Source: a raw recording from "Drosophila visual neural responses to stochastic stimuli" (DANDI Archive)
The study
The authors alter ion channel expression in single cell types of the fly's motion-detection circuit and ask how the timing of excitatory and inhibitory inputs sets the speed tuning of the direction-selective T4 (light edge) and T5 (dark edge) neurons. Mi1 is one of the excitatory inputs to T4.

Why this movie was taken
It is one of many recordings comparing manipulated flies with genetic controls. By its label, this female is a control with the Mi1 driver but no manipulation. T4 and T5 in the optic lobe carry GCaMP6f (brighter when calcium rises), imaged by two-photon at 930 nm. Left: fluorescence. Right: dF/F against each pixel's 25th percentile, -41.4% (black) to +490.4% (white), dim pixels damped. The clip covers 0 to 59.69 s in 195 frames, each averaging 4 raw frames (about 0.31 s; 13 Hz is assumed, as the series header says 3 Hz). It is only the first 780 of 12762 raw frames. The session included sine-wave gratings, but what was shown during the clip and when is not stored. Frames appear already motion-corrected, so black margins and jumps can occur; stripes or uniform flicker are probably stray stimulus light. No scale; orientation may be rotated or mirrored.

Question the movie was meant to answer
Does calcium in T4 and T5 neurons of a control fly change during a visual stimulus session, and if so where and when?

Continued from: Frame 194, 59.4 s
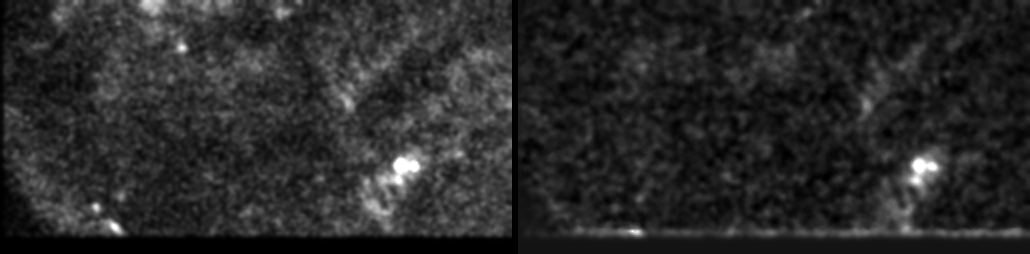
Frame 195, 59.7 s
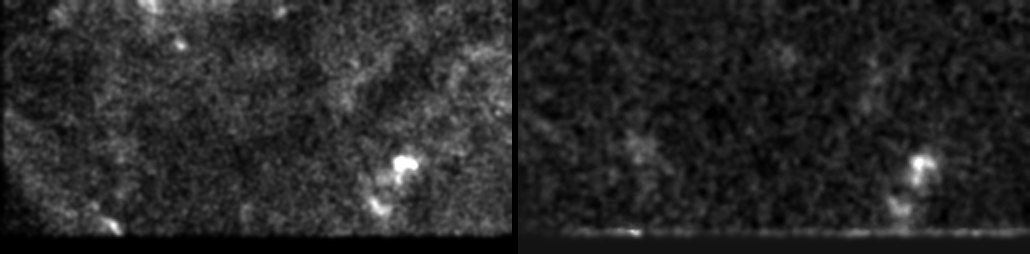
T4 and T5 processes near the cropped border are still active as the clip ends, so this third response is cut off before its calcium clears. The two adjoining spots dim in dF/F and blur into one with a short tail, while a separate spot nearer the border, only a faint tangle at 59.4 s, brightens. The same pair and border-side spot shared the strand at 10.5 s, so these are probably the same arbors, and the handover is not strictly one-way. The steady punctum shifts slightly and the tissue may refocus, which could also reshape such small spots.

The strip beside the dark gap has almost cleared. A faint, broad patch rises in the neuropil toward the curved tissue edge, at the very place where the 10.8 s sweep began and about as long after onset. It is probably the start of the same sweep, but with a single frame it stays tentative.

Overall, this control's neurons respond in three strong episodes about 24 to 25 s apart, with a weaker sweep after each of the first two. The sweeps reverse direction between cycles, and background light rises with the strong episodes and falls with the weak ones. A repeated sequence of light and dark edges is therefore likely, but speed tuning still needs the missing stimulus times.

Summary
T4 and T5 neurons compare excitation and inhibition arriving from neighbouring points in space with different delays. In other work, motion in the preferred direction depolarises them and opens calcium channels, which GCaMP6f reports. Here a weak initial signal fades and the population rests until about 8.3 s. A central band and a tissue-edge band then rise, and by 10.2 s the central band has cleared. From 10.8 to 12.6 s activity sweeps from near the curved tissue edge toward the dark gap, and it ends by 13.2 s as channels close and calcium is cleared.

A weaker sweep in the same direction follows at 23.1 to 26 s. A second strong episode runs from about 33 to 36 s: a central patch and a border cluster rise, then activity sweeps the opposite way, toward the tissue edge, at the same pace (about a quarter of the imaged width per second). Another sweep in that reversed direction runs from 46.5 to 48.3 s. A third strong episode starts at about 57.2 s, repeats the order of the first, and is still running at 59.7 s. Tissue movement affects puncta, rims and the cropped border, but sideways shifts are far too small to make the sweeps.

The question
Yes, calcium changes in this control fly, in localised groups: the central neuropil (9.2, 33.8, 58.2 s), the cropped border (9.5, 12.3, 33.8, 58.2 s), the strip beside the dark gap (9.5, 34.2, 58.8 s), the tissue-edge band (9.2, 11.7, 35.4 s, weaker at 58.2 s) and the travelling sweeps. Frames at 7.7, 20.9 and 36.6 s show rest.

The timing points to the stimulus. Activity rises in the same time windows in three other flies of this dataset, and background light outside the tissue rises during the strong episodes, stays high, then falls around the weaker sweeps. The same light cycle appears in a fourth fly with little clear response. Light edges exciting mainly T4, then dark edges exciting mainly T5, would fit. This is an inference: the stimulus record is missing, so directions, speeds and cell types are not established, and every time assumes 13 Hz.

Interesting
1. Sweeps run one way at 10.8 and 23.1 s and the other way at 34.5 and 46.5 s, with the two clearest ones on neighbouring strips. Opposite edge directions may excite different T4 or T5 subtypes in adjacent lobula plate layers. Confidence is moderate. Test: align the full recording to stimulus and map preferred direction for each strip.

2. The tissue-edge band responds twice in each of the first two strong episodes, and its second response drifts in opposite directions (11.4 to 12.0 s and 35.1 to 35.7 s). It may be a second retinotopic strip driven by the same edge. Confidence is moderate. Test: map receptive fields along both bands, with a calcium-insensitive red marker to rule out refocusing.

3. The sweeps during falling light reach less of the neuropil and lack the central band. T5 terminals may be fewer in this plane, or dark edges may drive these cells less. Confidence is low. Test: image T4 and T5 separately with light and dark edges of matched contrast.

